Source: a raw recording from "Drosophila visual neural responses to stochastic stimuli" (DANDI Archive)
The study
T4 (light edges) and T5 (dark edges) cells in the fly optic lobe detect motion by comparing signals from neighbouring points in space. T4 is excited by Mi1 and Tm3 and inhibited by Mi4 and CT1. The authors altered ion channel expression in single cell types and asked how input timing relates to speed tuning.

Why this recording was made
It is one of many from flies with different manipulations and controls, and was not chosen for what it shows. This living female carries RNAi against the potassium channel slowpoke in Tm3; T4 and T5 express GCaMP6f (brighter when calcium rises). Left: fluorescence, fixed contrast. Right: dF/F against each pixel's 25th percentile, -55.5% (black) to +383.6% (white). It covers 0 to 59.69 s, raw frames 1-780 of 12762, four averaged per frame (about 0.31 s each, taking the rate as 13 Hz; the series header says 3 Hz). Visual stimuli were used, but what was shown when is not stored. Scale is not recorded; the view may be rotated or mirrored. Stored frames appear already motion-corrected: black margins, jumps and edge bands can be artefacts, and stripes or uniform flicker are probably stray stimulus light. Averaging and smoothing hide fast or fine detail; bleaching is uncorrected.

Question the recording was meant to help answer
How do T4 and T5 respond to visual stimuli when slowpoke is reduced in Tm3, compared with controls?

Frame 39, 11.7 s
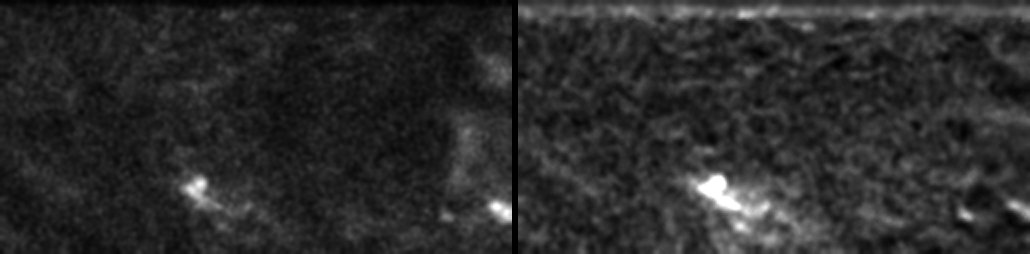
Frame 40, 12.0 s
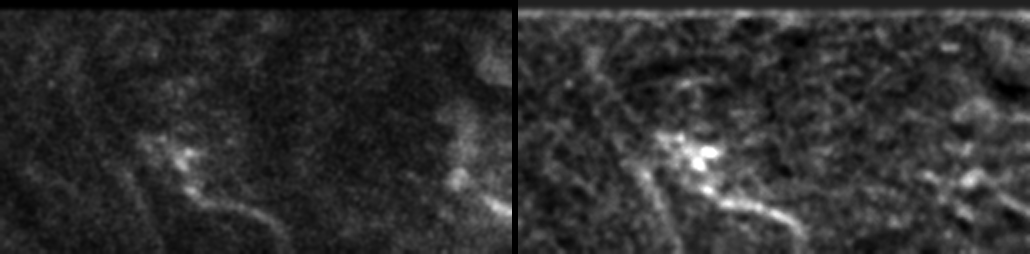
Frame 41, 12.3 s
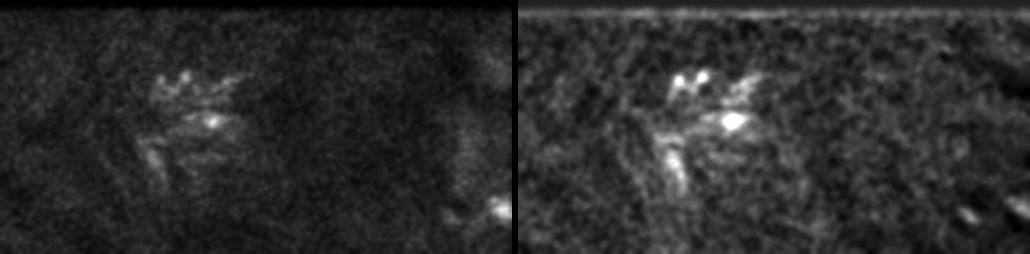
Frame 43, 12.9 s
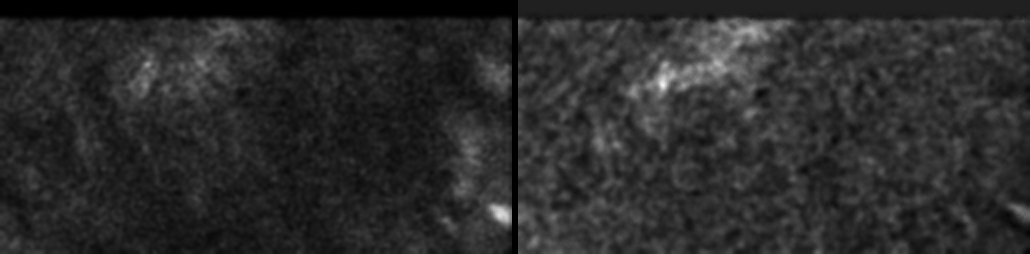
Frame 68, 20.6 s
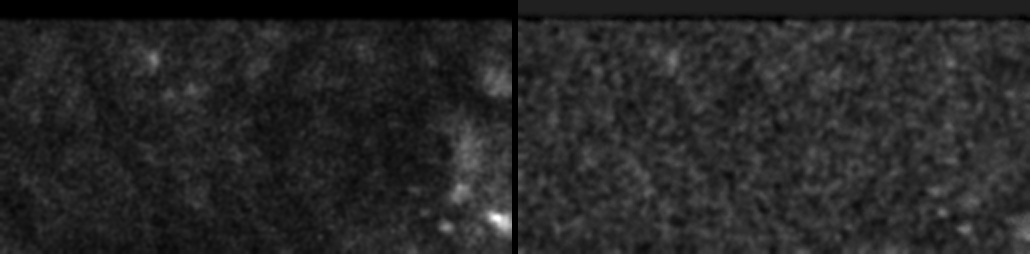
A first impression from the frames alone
A fibre bundle leads the light wave in one direction and trails it by about the same time in the other. Frames: fibres in this place brighten at about 9.2 s, roughly 3 s before the middle of the first-direction light wave (about 12.3 s). They brighten again at 36.6-37.8 s, roughly 3 s after the middle of the opposite wave (about 34.3 s). The early signal repeats at 56.0-57.2 s. The notes treat the early and the late signal as separate puzzles. Inference: one explanation covers both. The fibres view a part of the visual field that the edge meets early when moving one way and late when moving back, so they probably belong to columns outside the imaged terminals. Because they light for both directions, the bundle would hold axons of opposite-direction cells that share a retinotopic position, or a signal with little direction selectivity. Caveat: other fibres nearby also show at 13.5, 25.5 and 33.2 s, partly with tissue movement.

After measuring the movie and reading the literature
Fibres flash before one sweep, after the reverse
Fibres beside the imaged fly motion-detector terminals flash about 3 s before one light sweep and about 3 s after the opposite one, but the same bundle flashes at other times too, and this recording cannot tell whether the same fibres give the early and the late flash.

The decisive tests cannot be made here: a cycle average over the full recording, 13 Hz traces and single-fibre direction tuning. Those that could be run do not show that one fibre set gives both flashes.

T4 and T5 cells map the visual field in order, so a moving edge lights their terminals as a travelling wave. The first reader saw fibres beside them that led one wave and trailed the opposite wave by about the same time.

The events are real at bundle level. After registration, the bundle flashes at 9.2 s, 3.1 s before the wave, and at 37.2 s, 2.8 s after the opposite one. The early flash came in 2 of 2 sweeps; only 1 late sweep was recorded. Quiet windows gave no such signal in 13 of 13. But the bundle also flashes at 25.8 s and, most strongly, at 33.5 s.

Terminal times for the two strong waves sum to 46.46 s, and 9.2+37.2 s gives 46.4 s. Point by point the rule is weak: 11 of 63 early pairs are mirrored and 49 follow a fixed delay after epoch start. Across all six movies it is 36 of 210 against 133 of 210. One fly, 15983327, is mirrored in 8 of 10 pairs along a visible line; another, 15983172, in 0 of 99. Controls contain some, so slowpoke RNAi is not implicated.

I first took the 10 px gap between the early and late patches as proof of different fibres. A further test removed that: the two early flashes are 7-9 px apart, though nearby static tissue moved about 2-3 px, and early/late overlap is within a random-shift null. Focus, deformation or different active fibres could each move the patch. Same or different fibres remains open.

Stray light suggests alternating light and dark edges every 12 s; this is inferred, as the stimulus is not stored. The likeliest cause, also inferred, is that the tract holds fibres from several visual positions. EM shows chiasm bundles with multiple columns (PMC6797552), and edge timing is a standard way to locate T4/T5 receptive fields (PMC8769539).

Could processing make it? Averaging four frames can merge neighbouring fibres and hides sub-0.3 s order, but would not create a 3 s lead. Dataset motion correction and my registration can displace patches. The 60 s excerpt gives one late event. The dF/F panel's unregistered baseline was not used for the main-movie traces.

The source paper could not be opened. What remains new is small: early and late flashes visible in tract fibres, not a shown property of single axons.

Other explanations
(a) One fibre set at one outside position answering both directions, as first written: about 0.2. For: sums agree; 8 of 10 pairs in 15983327; the 57 s early map resembles the late map (0.46 unshifted, 0.83 with a 7 px shift; 98 of 155 px shared, though within the null of 0-135). Against: 11 of 63 pairs here, 0 of 99 in 15983172; 33.5 s flash unexplained. (b) Response at a fixed delay after the sweep starts (screen-edge or luminance onset): about 0.25 as a contributor. For: 9.2/33.5 s here and 8.3/32.0 s in 15983172 are about 24 s apart. Against: does not give the 37 s flash; 0 of 10 in 15983327. Spatial overlap of 9.2 and 33.5 s (394 px) is also within its null (290-404), so this rule is not proved at fibre level either. (c) Movement or focus as main cause: about 0.07. For: frames 32-33 smear, patch displacement between repeats. Against: still frames 31 and 120-122; recurrence at 57 s. Movement probably does affect where the patch appears. (d) The near-equal lead and lag is partly chance among five bundle peaks: about 0.2; no formal null for this choice was run.

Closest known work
Nearest, PMC8769539 (opened): T4/T5 terminals are retinotopic, and receptive-field centres are found by back-projecting responses to ON and OFF edges in eight directions after a 9.6 degree delay correction. Same: edge-response time gives position. Differs: terminals, not tract fibres; the passages read do not compare lead and lag. PMC6797552 (opened): EM of the second optic chiasm; a bundle holds neurons from multiple columns, and a T4 cell's outgoing and returning fibres often lie in different bundles. Same: explains mixed timing. Differs: anatomy only. PMC5047565 (search abstract only): lobula plate as a topographic map. Left as new: only that early and late flashes are visible in fibres beside the terminals.

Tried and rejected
My first conclusion, that early and late flashes come from different fibres, is withdrawn: the early flash itself shifts 7-9 px between repeats, and the early/late overlap is within chance. Low map correlations in a check (-0.27; 0.05-0.08 with small shifts) rose to 0.57 at the edge of a 10 px search; frames within the 9.2 s event agree poorly (0.70, 0.09, 0.59). Weak-wave test: only 2 fibre pairs, none mirrored. Not possible: cycle averages over 12762 frames, 13 Hz traces, tests of single-fibre direction tuning, a second late flash. No null was run for choosing lead and lag from five peaks.

